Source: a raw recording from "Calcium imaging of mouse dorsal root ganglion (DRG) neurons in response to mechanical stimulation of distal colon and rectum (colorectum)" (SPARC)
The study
The authors remove mouse colorectum with its spinal nerves and dorsal root ganglia (DRG, T12 to S1), keep them in 32–34 °C Krebs solution, stimulate the colorectum mechanically and then chemically, and image the ganglia to find which sensory neurons respond and where they lie.

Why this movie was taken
It is one of many recordings collected across ganglia, mice and stimuli, not chosen for what it shows. It films the T13 DRG of mouse 20200826 (zymosan group; sex and age not given), live and still connected to the colorectum. VGLUT2 sensory neurons express GCaMP6f, brighter when calcium rises; widefield. Only a small share of a ganglion's neurons serve the colon. The stimulus, inferred from the file name, is probably graded distension (15 to 60 mmHg); onset times are not recorded. Left: fluorescence, reduced in size. Right: the same field, aligned, showing local rise over baseline relative to surroundings (black none, white 6%), lightly smoothed; it hides field-wide changes, and focus shifts, movement or debris can light it up. Rings or crescents there during shifts are probably dust. One frame in 7 of 1225 is kept (175), so brief events can be missed. No time stamps or scale; complete recordings of this series last about 30–35 s.

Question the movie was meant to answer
Do any neurons in this ganglion change their calcium signal during the colorectal stimulus, and if so which, when and where?

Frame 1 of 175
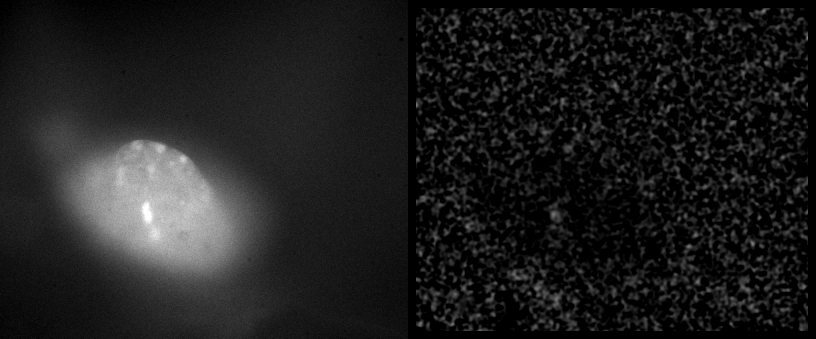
The T13 ganglion is essentially at rest, with its sensory neurons holding low calcium before any clear response to the colorectum. Each neuron here is pseudounipolar: its soma sits in the ganglion, while one axon branch runs to a peripheral target and the other would enter the spinal cord. In colonic afferents, wall stretch is known to open mechanosensitive channels in the endings. The resulting spikes travel to the ganglion, and those invading the soma open voltage-gated calcium channels, so GCaMP6f brightens. Distension, if that is the stimulus, would ask which few VGLUT2 neurons here serve the colon; zymosan in other work sensitises such afferents.

The ganglion glows as a hazy oval because out-of-focus neurons add their light, while individual round somata resolve along one margin. Two adjoining bodies near the middle, probably somata, are much brighter, which could mean high resting calcium, strong GCaMP6f expression or an unhealthy, calcium-loaded cell; brightness alone does not show firing. The brighter of the two coincides with a faint local rise, perhaps the tail of earlier activity, but a slight shift of so bright a cell would look the same. Faint patches along the ganglion's blurred border are equally weak, and no neuron is yet convincingly active.

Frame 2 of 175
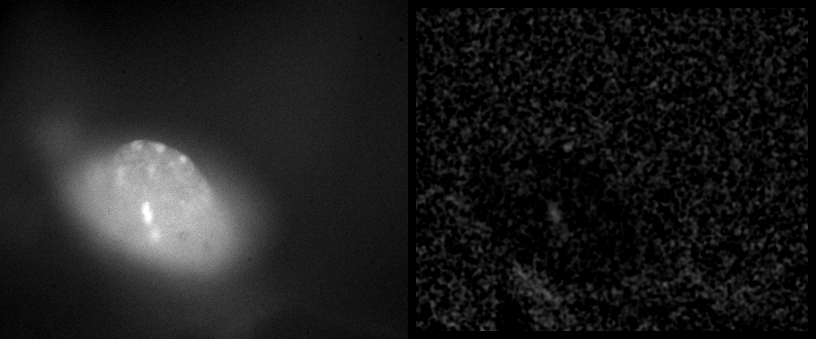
The ganglion stays close to rest over this roughly 0.2 s step, and no neuron shows a convincing calcium rise. The same marginal somata and the same bright pair stand out at unchanged brightness. The brighter of that pair keeps its faint local rise. GCaMP6f decays over several hundred milliseconds or more, so a fading signal from earlier firing could persist like this, but so could a small displacement of so bright a cell.

The weak band just outside the ganglion's lower border is now a little more continuous. It runs along the blurred edge rather than filling a round soma, so slight tissue movement or refocusing explains it better than firing. A tiny spot near the row of marginal somata is no stronger than the background flicker, so that neuron would need to brighten further, or stay raised, to count as active. Either the stimulus has not yet started, or it has not yet recruited any neuron visible here.

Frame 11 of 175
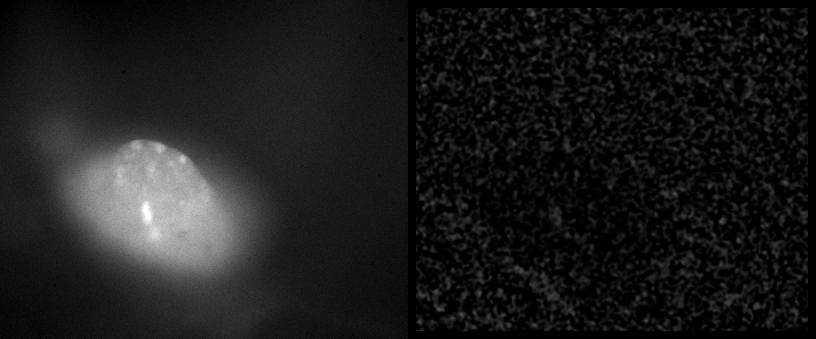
The ganglion's neurons remain at rest over these roughly 1.5 to 1.8 s, with no soma showing a new calcium rise, but late in the interval the tissue itself makes a small move. Two signals are lost, and not together. The faint local rise over the brighter of the central pair fades first, over about the first second, while the band along the lower border holds or slightly strengthens. The border band then drops by about a third within roughly a second, and the tissue just outside it rises a little.

During that second step the marginal somata and the pair shift together by about a twentieth of a soma's width. The border change is therefore best read as the blurred edge being displaced, not as calcium leaving a cell. A tug through the attached nerve, for example as the colorectum is filled, would move the whole ganglion in this way, but that is a guess.

The pair's earlier fade still fits either calcium being cleared after past firing or early bleaching, and the whole field does dim slightly at first. Its strong standing glow remains, and no colonic afferent has visibly been recruited.

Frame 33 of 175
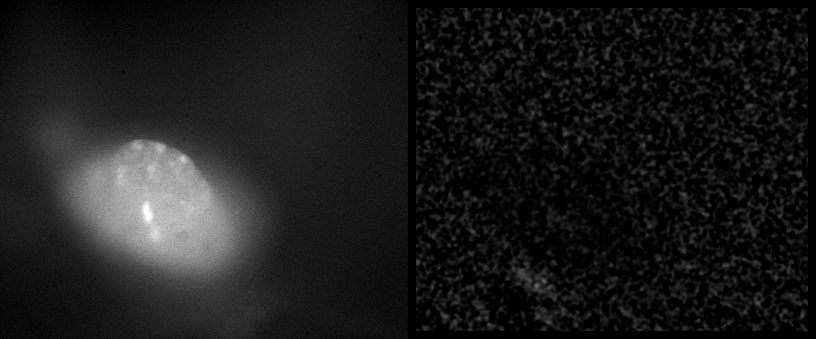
The T13 neurons still show no identifiable response over these roughly 4 s, while the ganglion probably stays displaced for most of the interval and then springs back. The marginal somata hold steady, and the bright central pair keeps its high standing signal; its weak local rise goes on fading unevenly, with none of the fast rise and slower decay expected of a spike-driven GCaMP6f transient.

The border band stays weak and nearly constant until about the last half second. It then strengthens by about half as the tissue just outside it dims, and the marginal somata and the pair move together in the direction opposite to the earlier shift. The displacement has thus lasted a little over 4 s and ended within a few tenths of a second, which is a held pull and release rather than slow settling.

The strengthened patch lies in the blurred glow just outside the edge, with no soma resolved beneath it. A deep neuron gaining calcium at the moment of release cannot be strictly excluded, but it would not explain why the whole ganglion moves at the same time.

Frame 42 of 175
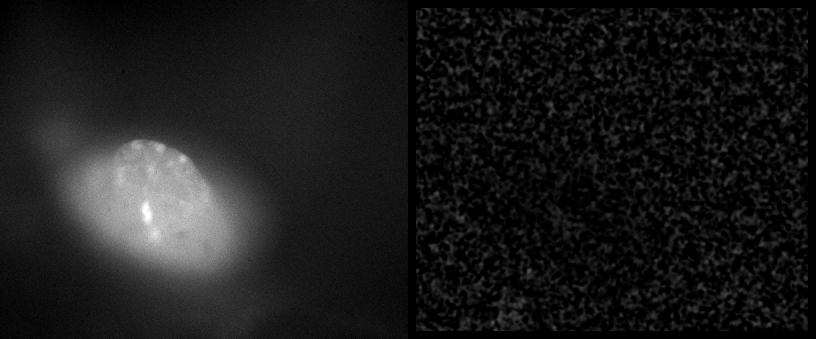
The T13 neurons stay at rest over these roughly 1.5 to 1.8 s, while the ganglion is probably pulled a second time. The marginal somata hold their brightness, the central pair keeps its standing glow, and no cell-shaped calcium rise appears.

The border streak persists along the ganglion's lower edge for a little over a second, with the tissue just outside it below its surroundings. It then falls to less than half within about 0.4 s, and the outer zone becomes faintly raised. The marginal somata and the pair shift together at the same moment, in the same direction as at the first displacement and slightly further. GCaMP6f in a neuron could fade this quickly, but a calcium transient would not move its neighbours or reverse a deficit beside it, so the deep-neuron alternative is now weaker.

This shift begins about 6 s after the first. Two similar moves suggest a repeated external pull, perhaps the colorectum being distended in steps, but two are too few to tell.

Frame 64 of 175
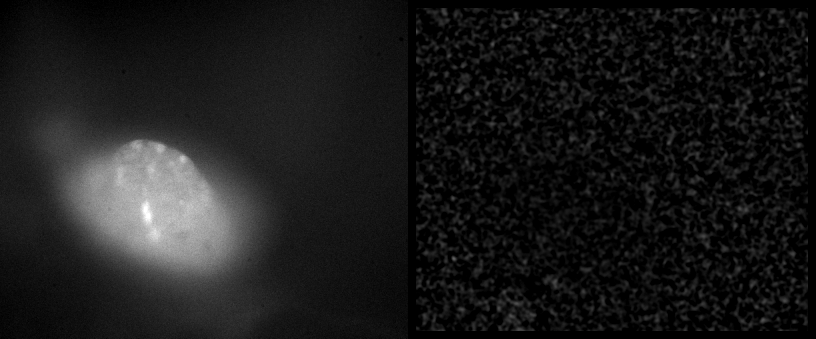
The T13 neurons still give no detectable calcium response over these roughly 4 s, while the ganglion probably stays held in its displaced position. The marginal somata stay at their standing brightness and the central pair keeps its strong glow, with no soma-sized rise above the flicker. If this hold is a distension of the colorectum, it has driven none of the resolved cells hard enough for the soma's GCaMP6f to report it; if it is not, those cells may simply not have been stimulated yet.

The only lasting signal is the faint patch beyond the lower edge. It stays in place for the whole interval, grainy and barely varying, without the peak and decay of a spike-driven transient. It lies in dim tissue clearly outside the ganglion, where a tiny change in scattered light becomes a visible percentage. The marginal somata and the pair also keep nearly the same shifted position throughout, so a sustained displacement is the likeliest cause.

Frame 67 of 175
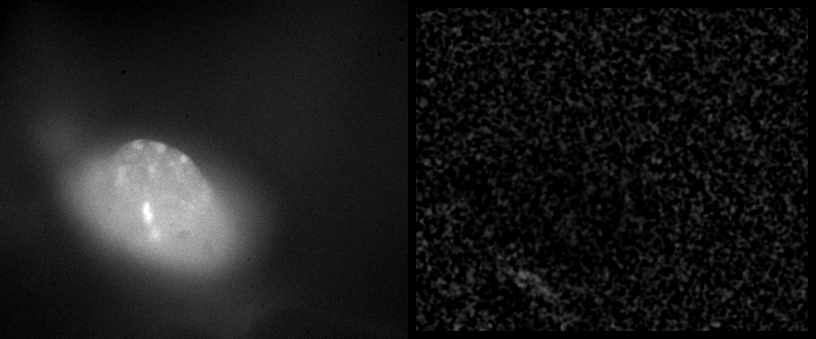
The T13 ganglion springs back toward its earlier position over these roughly 0.5 to 0.6 s, while its neurons stay at rest. The patch in the tissue beyond the lower edge fades within about two steps as the streak along the lower border returns and strengthens. The marginal somata and the central pair move together in the direction opposite to the last pull, by under a tenth of a soma's width. This reverses the earlier exchange between the same two zones, as expected when the blurred edge shifts, whereas a neuron gaining calcium would not need its neighbouring tissue to fade.

The displacement has been held for between 4 and 5 s, as long as the first one. Equal holds with abrupt onsets and ends look like a controlled stimulus more than drift. An earlier ex vivo study with the same mouse reporter raised colorectal pressure through 15, 30, 45 and 60 mmHg, each for 5 s (PMC6513768). This is therefore probably the end of a second distension step, transmitted through the attached nerve and tissue, although no pressure trace confirms it. No afferent among the resolved somata marked the step with a local rise.

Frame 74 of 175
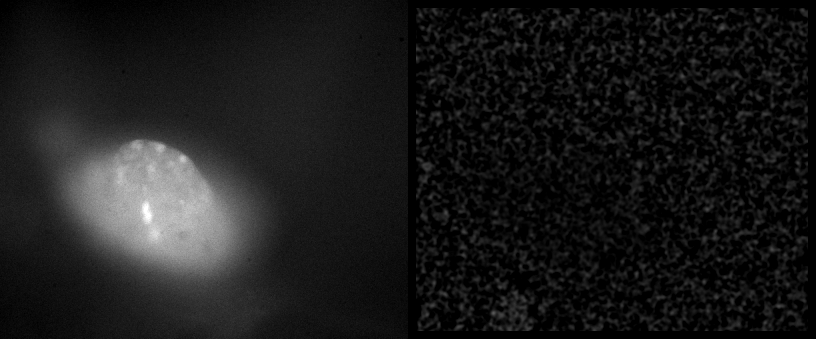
The T13 ganglion is probably pulled a third time over this 1.2 to 1.4 s interval, while its neurons stay at rest. The streak along the lower border first holds its strength, with the tissue just outside it below its surroundings. It then collapses within about 0.4 s, and the outer tissue becomes faintly raised as the former streak zone darkens. The marginal somata and the pair shift together at the same time, as far as at the second pull or slightly further.

The pull begins about 6 s after the second, the same spacing as between the first two, and follows a pause of about 1.5 s, again as before. Such regular pulls fit a stepped, timed distension of the colorectum better than irregular tugs on the nerve. Clearance of calcium from a deep, defocused soma might explain a fast fade, but not the opposite change next door or the movement of the whole ganglion, so I give the neuronal explanation little weight. The marginal somata and central pair show no clear local rise as the pull begins.

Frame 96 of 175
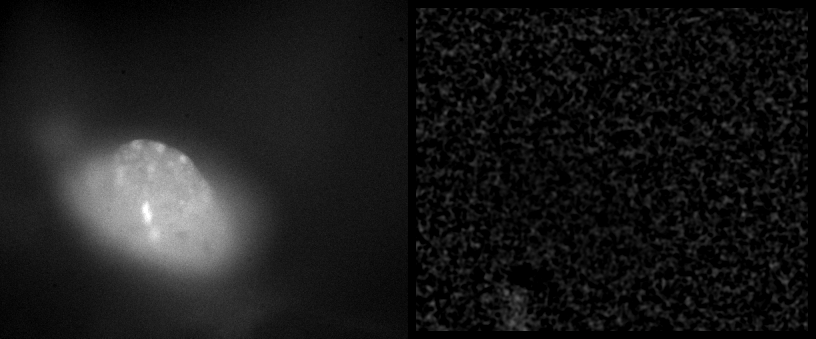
The T13 neurons remain without a detectable calcium response over these roughly 4 s, while the ganglion is held displaced for a third time. The marginal somata and the central pair keep their standing brightness, with no soma-sized rise above the flicker. If this is a third distension step, probably to a pressure above the noxious threshold for a mouse, it has not visibly driven any resolved soma, though sparse firing could go undetected.

The raised patch beyond the lower edge persists throughout. It climbs slightly during about the first two seconds and then levels off, at about a third above its strength in the second hold. The former streak zone beside it sinks below its surroundings within about the first second and stays there, again more deeply than before. A sustained rise alone could come from a neuron firing steadily, but this one lies in dim tissue outside the ganglion, with no soma visible and its paired deficit lasting as long.

The larger change suggests a stronger pull than last time, which would fit rising pressure. A very slow creep of the tissue is superimposed on the hold.

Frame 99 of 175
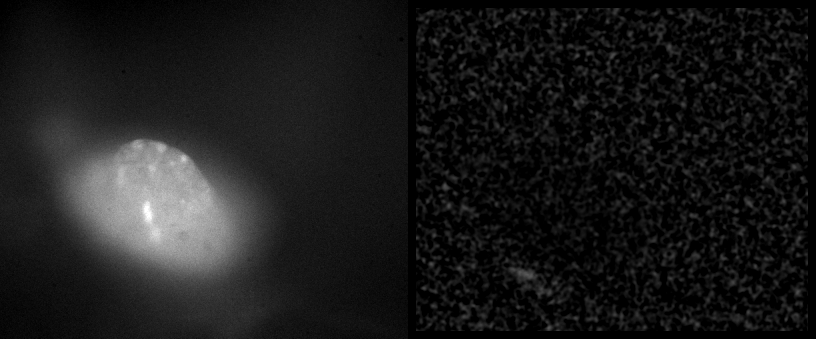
The T13 ganglion springs back once more over these roughly 0.5 to 0.6 s, with no neuron visibly responding. The patch beyond the lower edge weakens and the deficit beside it fills in, so the two zones briefly almost level out. A streak then appears along the lower border and strengthens, elongated with the edge rather than round like a soma. The marginal somata and central pair move together as this happens, so the ordered handover is tissue passing through an intermediate position, not a neuron starting to fire.

The third hold has also lasted between 4 and 5 s. Three equal holds at an even spacing of about 6 s make a timed external stimulus, most simply graded distension, the best explanation. Spontaneous colonic contractions are less likely to be so regular, and in an earlier preparation of this kind the bath contained nifedipine, which relaxes gut smooth muscle (PMC6513768). Pulsed perfusion could also be periodic but would not readily pull harder each time. A fourth, still larger pull after a pause of about 1.5 s would support stepped distension.

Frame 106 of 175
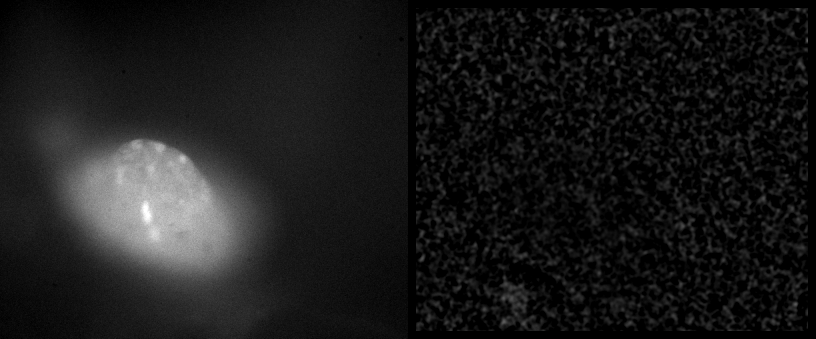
The T13 ganglion is probably pulled a fourth time at the end of these 1.2 to 1.4 s, while none of its neurons visibly responds. The streak along the lower border spreads lengthwise and holds for most of the interval. It then gives way within about 0.4 s to a raised patch in the tissue beyond, with a deficit where the streak had been. The marginal somata and the pair start to shift together as it collapses.

The pull comes after the pause of about 1.5 s that I expected, and about 6 s after the last onset. Four evenly spaced onsets match a series of distension steps, and four is the number used in an earlier study with this reporter (15, 30, 45 and 60 mmHg, PMC6513768). If so, this step would be the highest pressure, well into the noxious range, and the best chance so far to recruit a high-threshold afferent. Neither the marginal somata nor the pair shows a clear local calcium rise at this onset.

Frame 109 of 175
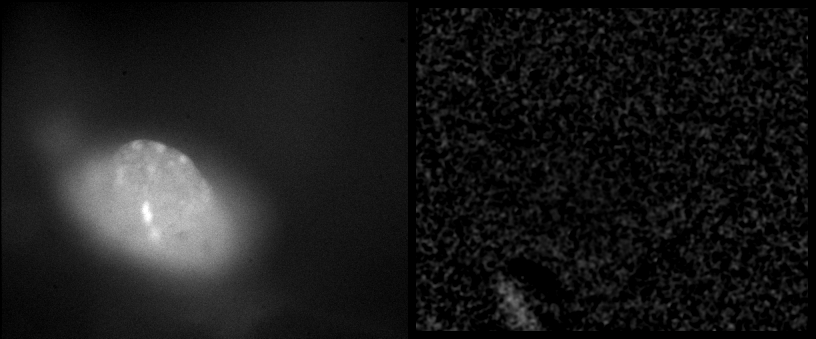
The T13 ganglion probably completes its largest displacement so far, while its neurons still give no clear calcium response. Tissue beyond the lower edge brightens most within the first 0.2 s, lengthens into a streak over the next step, then holds. The neighbouring deficit deepens and sharpens over the same steps.

The ganglion's outline, marginal somata and central pair look almost still, but only because the recording is kept aligned to the tissue. Fixed dark specks of dust jump across the field instead, and they show that the tissue has really swung by about a fifth of a soma's width, some three times further than at the previous pull. A nerve bundle or deep soma gaining calcium could brighten this fast, but would not move the ganglion or carve out a matching dark zone. Part of the pattern may be a defocused dust shadow displaced relative to the tissue.

The pulls have grown at each onset, as tissue movement would if colorectal pressure were being raised step by step. That remains an inference, because no pressure was recorded with the film.

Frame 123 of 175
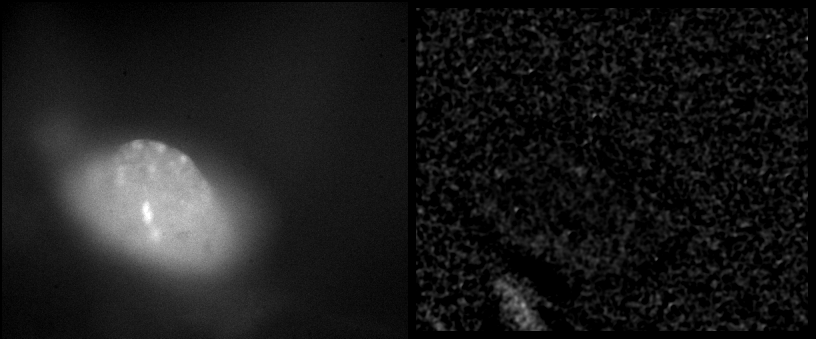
The T13 neurons still show no convincing calcium response over these roughly 2.4 to 2.8 s, while the ganglion stays in its most displaced position and creeps a little further. If this is the highest distension step, no resolved afferent has fired strongly to it. The patch beyond the lower edge persists and strengthens by about a fifth. The deficit beside it stays deep, and a very weak, grainy band appears just inside the ganglion. These bands follow the edge, as shifted or refocused light would, and none has the round outline of a soma or the peak and decay of a transient.

The dimmer of the central pair is weakly raised during this hold, by somewhat under 1%, and so is one marginal soma, while others stay level or fall slightly. Refocusing explains opposite changes in neighbouring cells better than firing does, but a weak response in the dimmer body cannot be excluded.

A tiny point inside the ganglion recurs in place but is far smaller than a soma. It sits on a fixed dark speck, so it is dust uncovered by the tissue's shift, not an active cell.

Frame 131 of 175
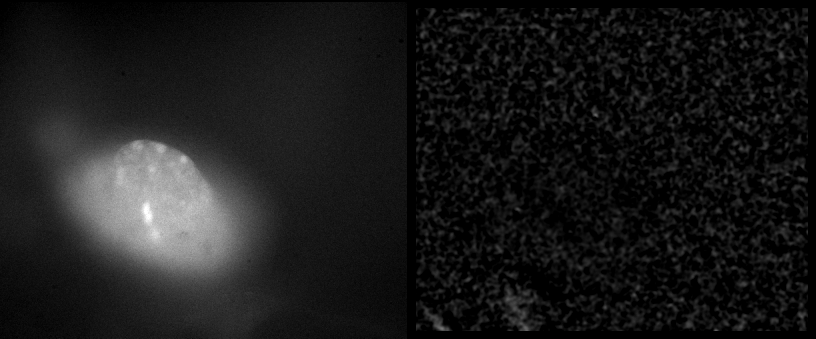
The T13 ganglion starts to swing back from its largest displacement over these 1.4 to 1.6 s, while its neurons still give no convincing calcium response. The patch beyond the lower edge, its neighbouring deficit and the grainy band inside the ganglion persist for roughly the first second. All three then weaken together within about 0.4 to 0.6 s, and by the end the inner band is lost in the flicker. The weak rise over the dimmer of the central pair goes at the same moment.

That shared timing matters most for the inner band and the pair, which lie over neurons. If afferents had been losing calcium there, the deficit outside would have had no reason to fill in simultaneously, and a tonic response would be expected to leave a short GCaMP6f tail after release. Displaced or refocused light remains the better explanation.

This hold has lasted between 4 and 5 s, like the three before it, so it probably marks the end of a fourth distension step. The marginal somata show no transient as the pressure, if that is the driver, is released.

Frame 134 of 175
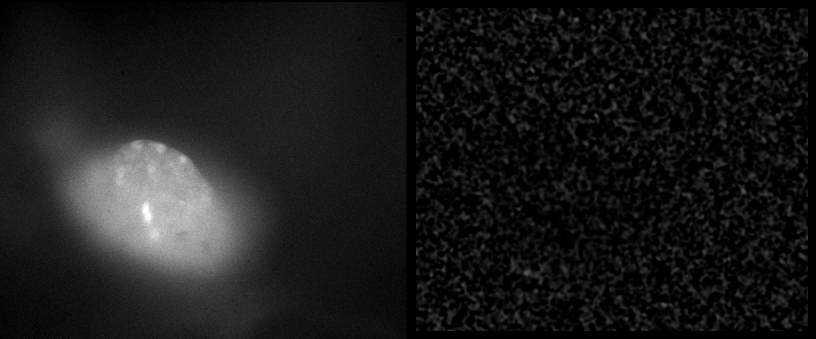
The T13 ganglion completes its swing back over these roughly 0.5 to 0.6 s, still with no neuron visibly responding. The patch beyond the lower edge fades to less than half, and the deficit beside it fills in. Both zones are almost level before a short, weak streak begins to emerge along the lower border. This is the order seen at earlier releases, so tissue passing through an intermediate position remains the best explanation. Fixed dust specks jump back across the field at the same time, confirming that the ganglion has moved by about a fifth of a soma's width.

The streak is weaker than after earlier releases and includes one slightly stronger spot. A deep soma starting to fire could look like this, but the spot has only just appeared, at the site where the shifts recur, so it is weak evidence for calcium entry. The slower recovery of the streak may mean that tissue stretched by the largest pull takes longer to settle. The marginal somata and central pair show no new local rise, so no colonic afferent is identified.

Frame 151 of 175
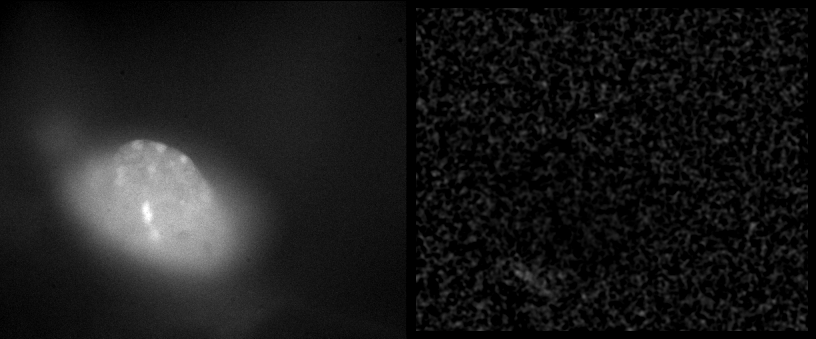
The T13 neurons still show no convincing calcium response over these roughly 3 to 3.4 s, while the ganglion settles after its largest pull. The weak streak along the lower border strengthens within about the first second as the last of the outer patch fades. It then persists to the end, wavering in strength and running along the edge through the site of the earlier spot. That spot has become part of an elongated band rather than growing into a round soma, so shifted or refocused light remains likelier than a deep afferent starting to fire.

A fifth pull at the earlier spacing would have come about a second into this interval, and none does. A series of four that then stops is what four distension steps followed by rest would give, whereas pulsed perfusion would be expected to continue. The colorectum is therefore probably no longer distended, and the resolved neurons show no delayed response or after-discharge. A lasting firing response could also plateau like the streak, but the marginal somata and central pair show no matching local rise.

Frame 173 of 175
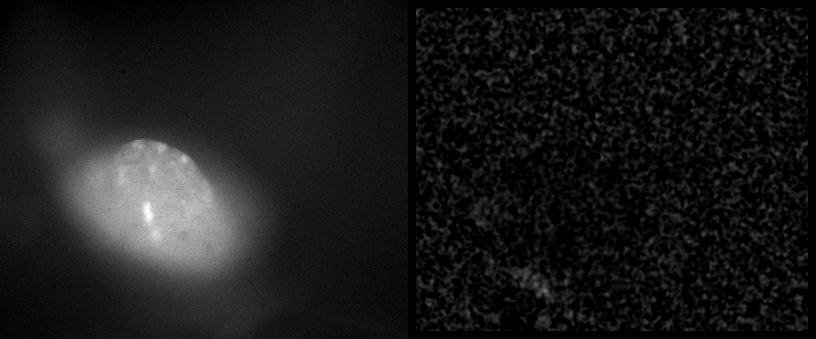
The T13 neurons still show no detectable calcium response over these roughly 4 s, and the ganglion stays near the position it had swung back to. The streak along the lower border persists, wavering and slightly stronger by the end, without collapsing. No fifth pull occurs, which fits a distension series that has ended. A deep afferent firing steadily could hold a plateau, but the band remains elongated and lies where the shifts recur. A second faint patch wavers on another stretch of blurred border, again with no resolved soma.

With the recording almost over, neither the marginal somata nor the central pair has shown a convincing transient. If the pulls were steps up to 60 mmHg, a stimulus too weak to recruit afferents is an unlikely reason. These neurons may not serve the colon, or those that do may lie out of focus. Low-threshold muscular afferents are also rarer in the splanchnic pathway, which thoracolumbar ganglia such as T13 supply, than in the pelvic pathway: about 10% against 21% of mechanosensitive afferents (PMC6288476). Sparse firing, deep cells and ganglion-wide changes could have been missed.

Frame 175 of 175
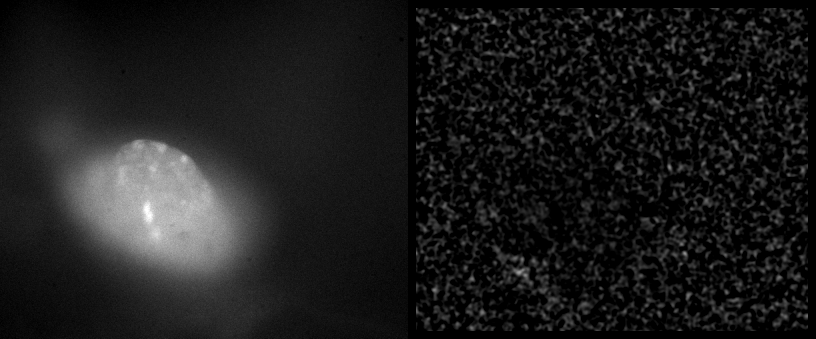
The T13 neurons reach the end of the recording without a detectable calcium response, and nothing new happens in these last 0.4 s or so. The marginal somata and the central pair keep their standing brightness. The grain strengthens everywhere in the final frame, including empty background, so it is measurement noise (probably less averaging at the end of the file), not widespread firing.

The streak along the lower border persists, but its strongest point moves from one end toward the other, so that point is probably flicker within the band, not a soma gaining calcium.

For the question asked, this movie identifies no responding neuron. Its only repeated changes are at the border, where four held displacements of increasing size probably mark four distension steps, and no resolved soma brightened clearly in any of them. That does not show that T13 lacks colonic afferents: the pressures are inferred, most cells are blurred, and weak, brief or ganglion-wide signals could escape detection.

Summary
Colonic sensory neurons in the T13 ganglion would be expected to turn wall stretch into spikes. Spikes invading the soma admit calcium through voltage-gated channels, and GCaMP6f then brightens quickly and fades more slowly. No resolved neuron clearly did this during the recording (about 30–35 s). The marginal somata showed no transient, and two adjoining central bodies, probably somata, kept a strong standing glow. A faint local rise over the brighter one faded, mostly within the first 1–2 s, without a clear transient.

The tissue, however, moved in a pattern. Four times the ganglion was displaced abruptly, held for between 4 and 5 s, and released for about 1.5 s before the next. The pulls began near 1–1.5, 7–8, 12.5–15 and 18–21 s, and the last was released near 22–26 s. Each was larger than the one before, the fourth about a fifth of a soma's width. During each hold a streak along the lower border gave way to a raised patch in the tissue beyond, and it returned on release. After the fourth, the streak stayed to the end.

Four equal holds of growing size fit graded distension; an earlier study with this reporter used 15, 30, 45 and 60 mmHg for 5 s each (PMC6513768). The border changes are therefore probably tissue pulled through the nerve and its attachments, perhaps with a displaced dust shadow, not firing.

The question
No neuron shows a convincing calcium response, so I cannot name a responding cell, time or site. Stimulus onsets were not recorded, but the four pulls probably mark them, which makes the negative result more useful: the resolved somata stayed quiet through all four probable steps. A soma-sized local rise of about 1.5% lasting around a second should have stood out. The dimmer central body rose by somewhat under 1% in the fourth hold and fell again on release. Refocusing explains this best, but a weak response cannot be excluded. Frames 42, 74 and 106 show the second, third and fourth pulls beginning, frames 67, 99 and 134 the releases, and frame 123 the largest hold. Most cells are blurred, and the local map hides field-wide changes, so sparse, brief or deep activity could have been missed. T13 may still contain colonic afferents.

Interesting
1. The ganglion moved in four escalating, evenly timed steps. The same hold length and spacing recur in distension recordings of an L1 and an L5 ganglion from other mice, and another recording of this ganglion shows its strongest border changes at the same frames as here. I am fairly confident that the distension protocol drives the movement, but not of the pressure at each step. A pressure log would settle it; a calcium-insensitive fluorophore would separate motion from calcium.

2. In that other recording of this ganglion, two somata brightened strongly, one of them as the first pull began. The same sites stayed within about 1% here. The two recordings may be at different depths, or the neurons may not respond at every trial. Repeating the distension at each depth, with retrograde labelling from the colon, would distinguish these.

3. The central pair stays bright without transients. This could mean high GCaMP6f expression, raised resting calcium or unhealthy cells. I am sure of the glow, not of its cause, and the brightest part is saturated in the fluorescence view, so small rises there could be hidden in that view. Ratiometric calcium imaging, a viability dye and a brief high-potassium pulse could separate these.

